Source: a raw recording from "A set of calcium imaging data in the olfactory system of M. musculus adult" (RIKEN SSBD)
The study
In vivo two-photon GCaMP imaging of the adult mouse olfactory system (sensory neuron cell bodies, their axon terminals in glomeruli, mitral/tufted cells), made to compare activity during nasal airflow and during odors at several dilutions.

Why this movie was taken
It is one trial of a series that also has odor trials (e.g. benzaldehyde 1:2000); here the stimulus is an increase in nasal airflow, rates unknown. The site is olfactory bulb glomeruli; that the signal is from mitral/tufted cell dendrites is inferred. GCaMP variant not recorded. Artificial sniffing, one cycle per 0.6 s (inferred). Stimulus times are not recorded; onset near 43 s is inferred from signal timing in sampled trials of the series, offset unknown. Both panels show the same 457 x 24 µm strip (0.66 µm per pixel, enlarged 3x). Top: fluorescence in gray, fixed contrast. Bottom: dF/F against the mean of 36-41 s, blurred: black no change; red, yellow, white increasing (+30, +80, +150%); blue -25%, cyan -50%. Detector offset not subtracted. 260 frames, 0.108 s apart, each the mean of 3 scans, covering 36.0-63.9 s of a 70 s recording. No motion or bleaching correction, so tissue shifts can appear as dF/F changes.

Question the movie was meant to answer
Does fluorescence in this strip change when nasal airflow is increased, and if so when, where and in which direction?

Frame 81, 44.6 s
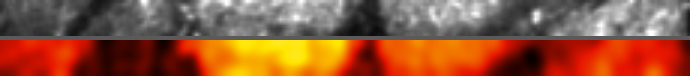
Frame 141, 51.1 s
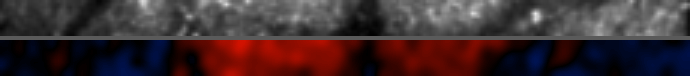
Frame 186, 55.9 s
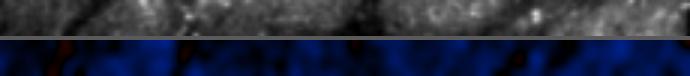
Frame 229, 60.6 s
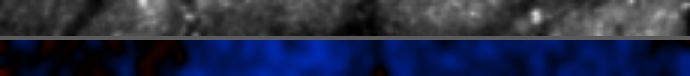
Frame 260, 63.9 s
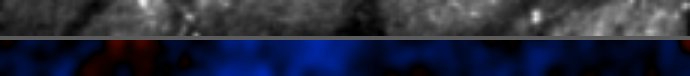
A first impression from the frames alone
Abrupt end of the response, then a long undershoot in which the sniff rhythm shrinks and later regrows. Seen: both glomeruli still answer sniffs at about 55.1 s, sit at or below baseline by 55.9 s, and stay below it. Measured in the notes: about 9 to 17% low across the gap, swing down to about 2-4% against 9% at rest. In the neighbour, mean level and rhythm recover together by 63.9 s. Inference: resting tufts carry sniff-driven calcium, and earlier strong flow temporarily withholds it, through adapted sensory axons or presynaptic inhibition. A pure baseline shift need not shrink the rhythm. This would be an after-effect of airflow on the next sniffs, largest where the response was largest and longest.

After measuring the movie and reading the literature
Smell-centre responses to sniffs shrink after stronger airflow
In one mouse recording, three patches of smell-processing fibres reacted less to each artificial sniff for several seconds after a spell of stronger nasal airflow, and the same three patches did so after an odor.

Some glomeruli in this strip carry a calcium ripple locked to each artificial sniff even at rest (peak-to-peak about 16, 20 and 13% in stretches A, B and C). At about 43 s extra airflow raises fluorescence; the response ends near 55.6 s and fluorescence falls below rest within a second.

What could not be tested comes first. There is no airflow log, no unstimulated trial, no second airflow trial and no measure of input. One trial of each stimulus was available.

What is seen is that the ripple shrinks. Just after the stimulus it is 0.27, 0.44 and 0.43 of rest in A, B and C (3 of 3), and 0.18, 0.10 and 0.53 after benzaldehyde in the same strip (3 of 3). The same fit on baseline thirds of the airflow trial gives 0.85-1.10. Dividing by current fluorescence leaves clear early loss. By 61.5 s B and C have mostly recovered and A has not (0.43).

The lowered mean is less secure. It is present in the pixels, but in the airflow trial the bright spot dims by as much as B and C and was already drifting before the stimulus. Only A stays below it. After odor, A and B do. The deficit ends sharply at the left puncta but not on the right, where dark tissue dims too. Sideways motion is too small to explain it; axial focus was not measured directly.

The preferred explanation, inferred, is reduced sniff-driven excitation after strong activation. B responds more to odor than airflow and then loses more ripple. Stretches recover at different speeds within a trial, and D keeps a large sniff rhythm after odor, so sniffing continued. Evidence against a simple rule: D, the largest odor responder, does not undershoot; C loses ripple after a small odor response; mean and ripple change in matching proportion only roughly in A and B and not in C. In the airflow trial, B and C lose ripple equally, as a drop in delivered flow would predict; A's late lag, and the unreduced but noisy ripple in D and E, speak against that as the whole account. Sensory adaptation, presynaptic inhibition and postsynaptic suppression cannot be separated.

The nearest paper opened, PMC4585128, shows habituation of glomerular odor responses attributed to the periphery. Airflow alone drives respiration-locked mitral firing (PMC3027679), and suppressed mitral/tufted calcium often accompanies reduced glutamate (PMC8059884). What remains new, in one trial, is a seconds-long loss of ordinary sniff responses after an airflow step. The likely source paper was not readable and may plot it. This is a modest new case of a known kind.

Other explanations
1. Lower or weaker delivered flow after the step back (about 20% for the airflow trial). For: B and C match (0.44/0.43, later 0.81/0.75); dark tissue between them (gap2) also loses rhythm (0.33), though that may be out-of-focus light from B. Against: A recovers later than B and C; D and E show no reduction of their weak rhythm in 56-64 s (D 1.1-1.8, E 0.9-2.8 of rest, noisy); the odor trial shows stretch-specific recovery.
2. Slow dimming, focus or motion (about 10% as main cause of the rhythm loss, but plausibly much or all of the mean deficit of B and C in the airflow trial, since the spot falls as much). Against for the rhythm: displacement <=0.26 px horizontally and <=0.08 px vertically; a full-pixel shift changes A and B by 6-9% vertically, <1% horizontally; sharpness near the spot fell only slightly (0.55 to 0.52-0.53) and was steady in the puncta and C. Axial focus was not measured directly. By 61.5 s B's raw ratio 0.81 becomes 0.90 after dividing by current fluorescence, so its late loss is close to plain dimming.
3. Postsynaptic after-hyperpolarisation or lateral inhibition (about 10%): not separable with postsynaptic calcium.
4. GCaMP nonlinearity at low calcium: may exaggerate the rhythm loss; cannot start it (inference).

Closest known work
Nearest: PMC4585128 (opened in passages): 30 s of odor reduces later glomerular odor responses for minutes, not responses to olfactory nerve stimulation, so peripheral. Same: activation leaves a glomerulus less responsive. Left as new: the test stimulus is ordinary sniffing, the conditioning stimulus includes airflow without a named odor, and the time scale is seconds.
PMC8059884 (opened in passages): mitral/tufted calcium suppression often goes with glutamate below baseline, ascribed to OSN adaptation, receptor-level inhibition or external tufted inhibition. Differs: odor, mainly during stimulation in the passages seen.
PMC3027679 (opened in passages): deodorized airflow drives respiration-locked mitral firing in rat; low flow lowers firing. Supports rival 1; no after-effect in passages seen.
PMC13116878 (opened in passages): resting glomerular calcium falls with nostril plugging; no airflow-step after-effect in passages seen.
PMC3610170 (opened in passages): sniff-by-sniff summation with habituating amplitude; warns that offset signals need sniff records.
PMC3578271 (opened in passages): OFF and inhibited juxtaglomerular responses; not this dip.
PMC6175855 (opened in passages) and PMC10904487 (opened in passages): nothing comparable in passages seen.
Not opened: PMC7378796, PMC12506969 (search abstracts only).

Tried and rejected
Phase-correlation registration failed on a software error; replaced by template correlation with a known-shift control that recovered +1,+3 px and sub-pixel least squares. A per-stretch map test was uninformative: the dip map correlates with the peak map (-0.73 A, -0.78 B) but better with plain baseline brightness (-0.81, -0.87). Spot-referenced means weakened the mean deficit in B and C. Undershoot scaling with response across glomeruli: rejected by D and by E, which in the odor trial dips -10% early with little resting rhythm. Repeated frames: none; saturation <=4% in A, B, C. Sniff phase drifts 50-60 degrees in B and C over the airflow trial, consistent with a small error in assumed rate.
Processing: the additive detector offset changes percentages, not swing ratios; 3-scan averaging leaves about 5.6 frames per sniff and acts equally before and after; gamma was inverted. The 36-63.9 s excerpt hides full recovery and earlier baseline drift. Blur and out-of-focus light can spread a glomerulus's signal into dark tissue (gap, gap2).

